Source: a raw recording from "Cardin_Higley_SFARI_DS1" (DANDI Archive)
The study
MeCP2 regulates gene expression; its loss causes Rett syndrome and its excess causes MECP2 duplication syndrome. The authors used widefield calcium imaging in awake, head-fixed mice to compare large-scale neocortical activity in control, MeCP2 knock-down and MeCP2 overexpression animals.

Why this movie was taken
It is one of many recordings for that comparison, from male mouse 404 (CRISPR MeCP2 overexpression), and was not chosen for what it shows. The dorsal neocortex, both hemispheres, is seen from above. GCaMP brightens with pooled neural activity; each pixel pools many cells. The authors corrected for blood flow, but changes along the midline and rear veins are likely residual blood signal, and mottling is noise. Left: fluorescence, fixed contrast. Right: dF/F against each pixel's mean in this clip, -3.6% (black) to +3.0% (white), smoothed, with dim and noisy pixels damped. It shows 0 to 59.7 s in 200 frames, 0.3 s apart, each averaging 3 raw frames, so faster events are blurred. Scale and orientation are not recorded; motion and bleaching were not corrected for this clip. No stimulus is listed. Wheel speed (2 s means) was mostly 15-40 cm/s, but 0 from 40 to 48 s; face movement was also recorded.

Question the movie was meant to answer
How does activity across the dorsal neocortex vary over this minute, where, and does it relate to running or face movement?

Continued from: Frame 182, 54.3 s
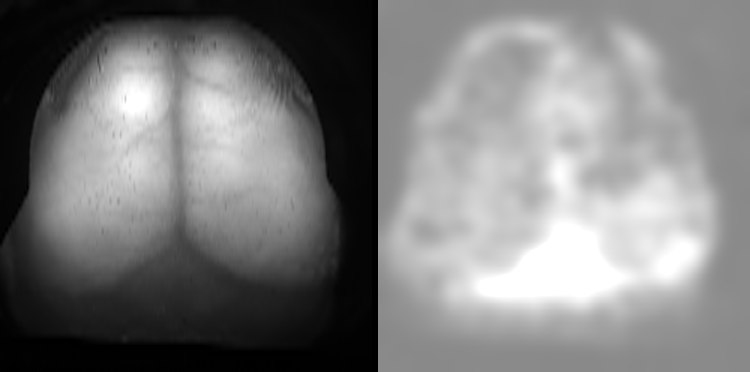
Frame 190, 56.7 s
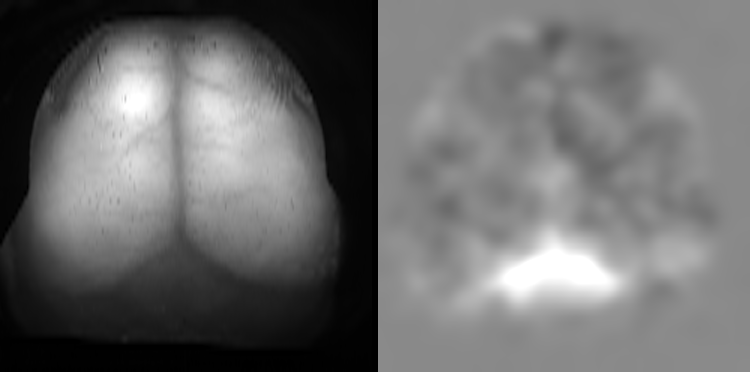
Neurons across both hemispheres probably fire less as this broad rise ends, and frontal cortex sinks slightly below average although running has resumed. The rise lasts longer than the earlier one-second pulses: most cortex is still 1-2.5% high at 54.6 s, and posterior and central areas remain 1-1.7% high at 55.2 s, when frontal cortex around the bright spot has already dropped to about average. Central and posterior areas are only about 0.5-0.8% high at 55.5 s, most cortex rebounds to about 0.5-1% at 55.8 to 56.1 s, and by 56.7 s frontal cortex is about 0.5% low while posterior cortex is at or just above average. Waning arousal after running restarts could withdraw shared drive this way, with the front again leading.

The sinus junction shrinks with the cortex at 55.5 s, so blood or movement probably exaggerates that step. It then expands again by 56.4 s as cortex falls further, which makes the later decline harder to blame on one venous signal. The posterolateral focus of 54.3 s fades gradually over about a second and merges into the general posterior rise, so it is weak evidence for separate sensory drive.

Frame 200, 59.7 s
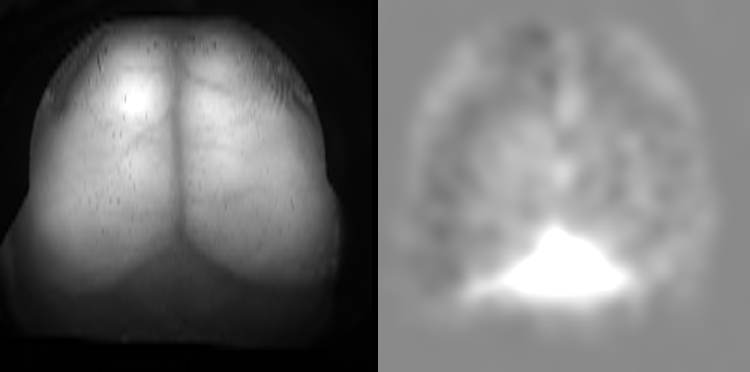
Neurons in posterior cortex probably stay more active than frontal cortex from 57.3 s, before both hemispheres rise modestly together. Probable visual and neighbouring areas reach about 0.6-1% above average at 57.3 to 57.6 s while frontal cortex is about 0.4% low, and posterior cortex of the hemisphere without the frontal spot holds about 1% to the end. The sinus junction is at its weakest in this interval from 57.0 to 57.6 s but still bright, so vein signal spreading into posterior cortex remains possible; differing sensory and motor drive could also produce the split.

Frontal cortex is near average from 57.9 s, and at 59.1 s most cortex is about 1% high. The midline and rim brighten in the same 0.3 s step, so blood or movement inflates this rise, which has largely faded from frontal cortex by 59.7 s.

Across the minute, activity fluctuates over seconds, and neither speed nor facial movement tracks it clearly during running. The clearest behavioural link is the central-posterior deficit when both wheel and face fall quiet, reversed by a pulse at 47.4 to 47.7 s as the face moves again and before the wheel turns appreciably. One blood-confounded pause cannot establish it, or separate face from wheel.

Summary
Neurons across the dorsal neocortex share thalamic, neuromodulatory and callosal inputs, so distant areas often rise and fall together, and GCaMP reports this as pooled calcium. Here matching areas of the two hemispheres move almost as one, and most stay within about 1-3% of their average, fluctuating over about one to several seconds during running. The clearest pulse, probably neuronal in part, peaked at 12.9 s. Frontal cortex fell first, leaving posterior cortex raised at 13.5 s, and a broad dip followed at 14.1-14.7 s. Slower spells occurred too, about 0.7% high at 4.8-8.1 s and about 0.7% low at 28.5-33.3 s.

A venous swing probably dominated the brief darkening at 33.0 s. During the pause, central and posterior cortex stayed about 1.5-2% low from 41.1 to 44.4 s, frontal cortex less so, and nearly all cortex reached its lowest level, about 2-3% low, at 44.7-45.6 s. It recovered to average by 47.1 s, and a broad pulse peaked at 47.4-47.7 s. After running resumed, posterior cortex averaged about 1% high and frontal cortex about 0.3% high, while the sinus junction stayed mostly bright to the end.

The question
The movie answers this partly. Activity varies mainly as swings shared by both hemispheres, with brief differences between frontal and posterior cortex (12.9-13.5 s, 21.6-22.8 s) and a longer one from 57.3 s. Within running, neither speed nor facial movement, in 2 s averages, tracks cortical level clearly. The best behavioural link is the pause: wheel speed is zero, facial movement falls to 11-17 of 100, and central and posterior cortex sink. Facial movement returns to 30 in the 2 s that contain the 47.4-47.7 s pulse, while the wheel still averages zero, so that pulse precedes sustained running; whether the face or cortex leads is unresolved. Another recording of this mouse, and recordings of a control and a knock-down animal, also show lower central cortex when the wheel is still, so this is not evidence for an effect of MeCP2 overexpression. Blood remains the main doubt: midline and cortex rise and fall together without visible lag, and cortex labelled with an inert fluorescent protein also brightens when mice start to run [PMC12119086].

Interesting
1. Frontal cortex quietens before posterior cortex at 13.2-13.8 s and again at 54.9-55.2 s. Shared drive may end earlier in motor areas, or visual areas may respond longer. Confidence is low: over the whole minute the two change mostly within the same 0.3 s, with only a slight frontal lead, which recurs in this mouse's other recording but not consistently in other mice, and blood may prolong posterior signals. Test lags over many pulses at full frame rate, against a calcium-insensitive channel.

2. The sinus junction is dark through the pause until 47.1 s and mostly bright from 48.6 s to the end. Venous volume or brain position under the skull may change with behavioural state; the image as a whole does not shift measurably. The junction is also darker at rest in this mouse's other recording and in the control, but not in the knock-down animal, where central cortex still falls, so the two can dissociate. The shift is clear, but its cause is uncertain, and earlier running showed no such steady state. Test with reflectance imaging and many transitions.

3. Posterolateral cortex of the hemisphere without the frontal spot outlasts the 47.7 s pulse, still about 2% high at 48.3 s. Whisker or auditory input could sustain it. Confidence is low, since this is one event. Test with atlas alignment, whisker video and sensory mapping.

